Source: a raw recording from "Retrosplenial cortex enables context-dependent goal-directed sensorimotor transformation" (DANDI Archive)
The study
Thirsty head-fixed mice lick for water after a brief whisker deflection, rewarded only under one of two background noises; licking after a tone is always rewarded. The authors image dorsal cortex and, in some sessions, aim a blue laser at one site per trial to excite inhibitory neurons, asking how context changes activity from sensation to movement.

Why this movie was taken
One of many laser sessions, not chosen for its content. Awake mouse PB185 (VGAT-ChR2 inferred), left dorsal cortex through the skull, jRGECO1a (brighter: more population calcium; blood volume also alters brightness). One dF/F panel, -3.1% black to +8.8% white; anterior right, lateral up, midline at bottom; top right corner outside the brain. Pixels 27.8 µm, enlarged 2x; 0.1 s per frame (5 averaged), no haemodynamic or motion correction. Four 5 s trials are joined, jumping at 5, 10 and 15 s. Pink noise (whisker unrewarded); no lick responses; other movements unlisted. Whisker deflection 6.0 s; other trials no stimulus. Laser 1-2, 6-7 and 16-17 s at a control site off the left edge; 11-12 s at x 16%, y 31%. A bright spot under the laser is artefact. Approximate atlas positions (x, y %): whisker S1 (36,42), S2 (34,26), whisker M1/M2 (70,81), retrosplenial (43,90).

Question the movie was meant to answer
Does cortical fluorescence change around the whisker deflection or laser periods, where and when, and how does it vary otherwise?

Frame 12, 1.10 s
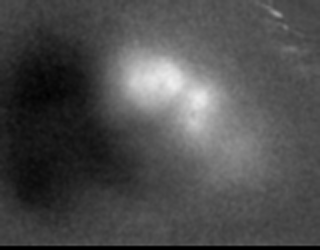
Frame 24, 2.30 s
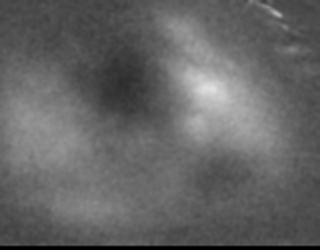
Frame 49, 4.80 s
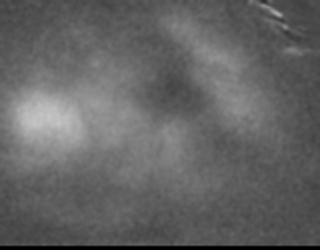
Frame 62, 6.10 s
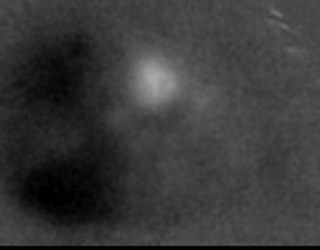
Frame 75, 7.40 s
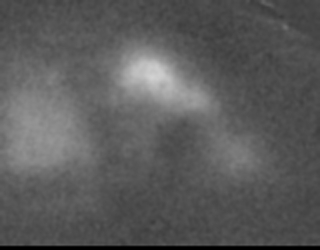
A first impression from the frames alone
The control laser site is probably not inert: posterior cortex stays down until the light ends, three times of three. In all three control-laser periods (frames 11-21, 61-72, 161-171) posterolateral cortex drops at or just after onset, stays below baseline nearest the site, and recovers only 0.1-0.2 s after offset. Depth varies greatly within one period: nearly all of posterior cortex is past the lower limit at 6.8 s (frame 69), but it is only partly dark at 6.2 s (frame 63). Unprompted posterior troughs (13.7, 19.6 s) are briefer or centred more medially. Inference: scattered light recruits ChR2 inhibitory neurons and the depth depends on ongoing cortical state. Blue light seen by the eye, or an optical effect, is also possible. If real, control trials are an imperfect baseline for the silencing map.

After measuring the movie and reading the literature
A "harmless" control laser may quieten posterior cortex
When the laser was parked just off the imaged cortex as a control, activity at the back of the cortex stayed low and returned within about 0.3 seconds of the light going off in three trials of three in one mouse's clip, with partial repeats elsewhere, so this control may not be fully inactive; the cause is untested.

What is missing comes first: no no-laser trials from this session and no ChR2-negative jRGECO1a mouse under the off-brain beam were available. The cause is therefore untested, and two of three onsets go against tight locking.

In optogenetic mapping, the comparison trial can fire the same laser at a spot off the brain. The source paper calls such trials non-stimulated. In this clip, in 3 of 3 such periods, posterior cortex, probably visual, sat at -1.4 to -1.9% dF/F, whereas no laser-free window fell below about zero. It stayed low through the light and stepped up by more than 4% after it ended. The trough is centred 9% in from the left edge and fades anteriorly, while barrel and frontal cortex kept bursting, so the image was not simply dimmed.

The first reader's timing needs correction. In two of three trials the fall began 0.2 s before the light and then deepened. A spontaneous dip or a cue may have come first. The no-laser movie of this mouse has similar, interrupted, deep dips.

Because the laser always falls at the same point of the trial, I compared 8 control periods with 8 on-brain laser periods from the same four movies. The posterior edge fell in 7 of 8 control periods, on average -2.46% against -0.41% on-brain (p 0.014). Without the main clip the edge difference remains (5 v 5 far sites, p 0.036), but the wider posterior area does not reach significance (p 0.147). One rewarded licking trial rises, and several on-brain beams lower the posterior edge somewhat. The calcium-insensitive mouse shows no step, with uncertain timing.

The best explanation, by inference, is scattered blue light recruiting inhibitory neurons at the posterior edge, followed by network spread. The nearest paper opened, PMC6892606, shows silencing exceeding the light and rebounding at offset. Light reaching the eye remains the main biological rival; published stray-light responses are excitatory (abstract). Blood flow is too slow (established knowledge), and photoactivation brightens jRGECO1a.

The passages read do not report this. The Fig. 4C caption indicates control image series where it might be visible. ChR2-negative imaging described there used beams on wS1 and wM1/2. Lick and imaging analyses use control trials as reference; whether any conclusion changes is unknown. The decisive test is to average all control-beam trials, with and without ChR2, against trials with no laser. Evidence so far is one clean session with partial repeats in three mice: a new instance of a known light-spread problem.

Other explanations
1. Spontaneous or arousal-linked troughs that coincided with light (about 15%). For: early falls at 0.8 and 15.8 s; look-alikes at 16.5-17.7 s in the no-laser movie; few independent windows. Against: three releases at light offset; control v on-brain difference at the same trial phase.
2. Light seen by the eye, or a cue such as mirrors turning to the control position (about 15%). For: posterior location; falls just before light in two trials; searched text of the paper gave no hit for masking light. Against: stray laser light is reported to excite visual cortex (abstract of PMC11543908); far sites average +0.36 at the edge against -2.46 for control. The control position may differ in glare or sound, so not excluded.
3. Optical or indicator effect (about 5%). Blue light brightens jRGECO1a, frames were interleaved with pulses, other areas stay bright, tdTomato flat with uncertain timing. A negative jRGECO1a effect from the off-brain beam is untested.
4. Light-driven vessel dilation (about 5%). Known without opsin; a 4% recovery in 0.3 s is too fast (established knowledge). No haemodynamic correction was applied.

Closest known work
Nearest opened: PMC6892606 (passages): blue-light silencing in VGAT-ChR2 mice has ~1 mm resolution, spreads beyond the light, fast-spiking cells activated up to 1.5 mm, rebound at offset. Same: candidate mechanism and offset behaviour. Differs: beam on cortex, spiking. What is left as new: a beam meant to be off the brain coinciding with lowered posterior calcium.
PMC11543908 (opened, passages; result taken from abstract): 473-637 nm fibre light activates visual cortex without opsin. Differs: excitation.
PMC4686123 (opened, passages): optogenetic light activates retina and biases behaviour. Differs: no off-brain control suppression.
PMC5290324 (opened, passages): blue light alone dilates vessels. Differs: haemodynamic.
PMC8324299 (opened, passages): scanning inactivation with no-laser trials as baseline; no off-brain suppression in passages read.
PMC8457825 (not opened, abstract): inactivation changes activity outside the target. Differs: on-brain beam.
PMC13313688 (opened, passages): source; treats the beam as non-stimulating.

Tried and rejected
Whole-field dimming or clipping: rejected, anterior cortex stays active, clipping limited to a few frames. Clock error: rejected within ~0.1 s by the spot.
Excerpting and averaging: the laser always falls 1-2 s into a 5 s trial, so trial structure is confounded; tested against 8 on-brain trials at the same phase. Subtracting one 25th percentile per pixel shifts a whole trace and cannot create steps; 0.1 s averaging cannot create a 0.2 s early fall; joins lie 1 s from the laser (inference). Clips were not chosen for content, but three trials are a small sample.
Tight onset locking: not supported; best sliding onset 0.9, 6.1, 16.0 s in main and scattered elsewhere.
My first-draft statement that anterior beams give no trough was too strong: in other6 the (94,46) and (49,46) trials have negative posterior contrasts (-1.00, -0.78), though 0 of 9 and 6 of 9 frames lie below both flanks.
tdTomato as full negative control: rejected (timing, genotype). Literature searches found no paper on an off-brain control beam suppressing cortex (open papers, titles and abstracts).

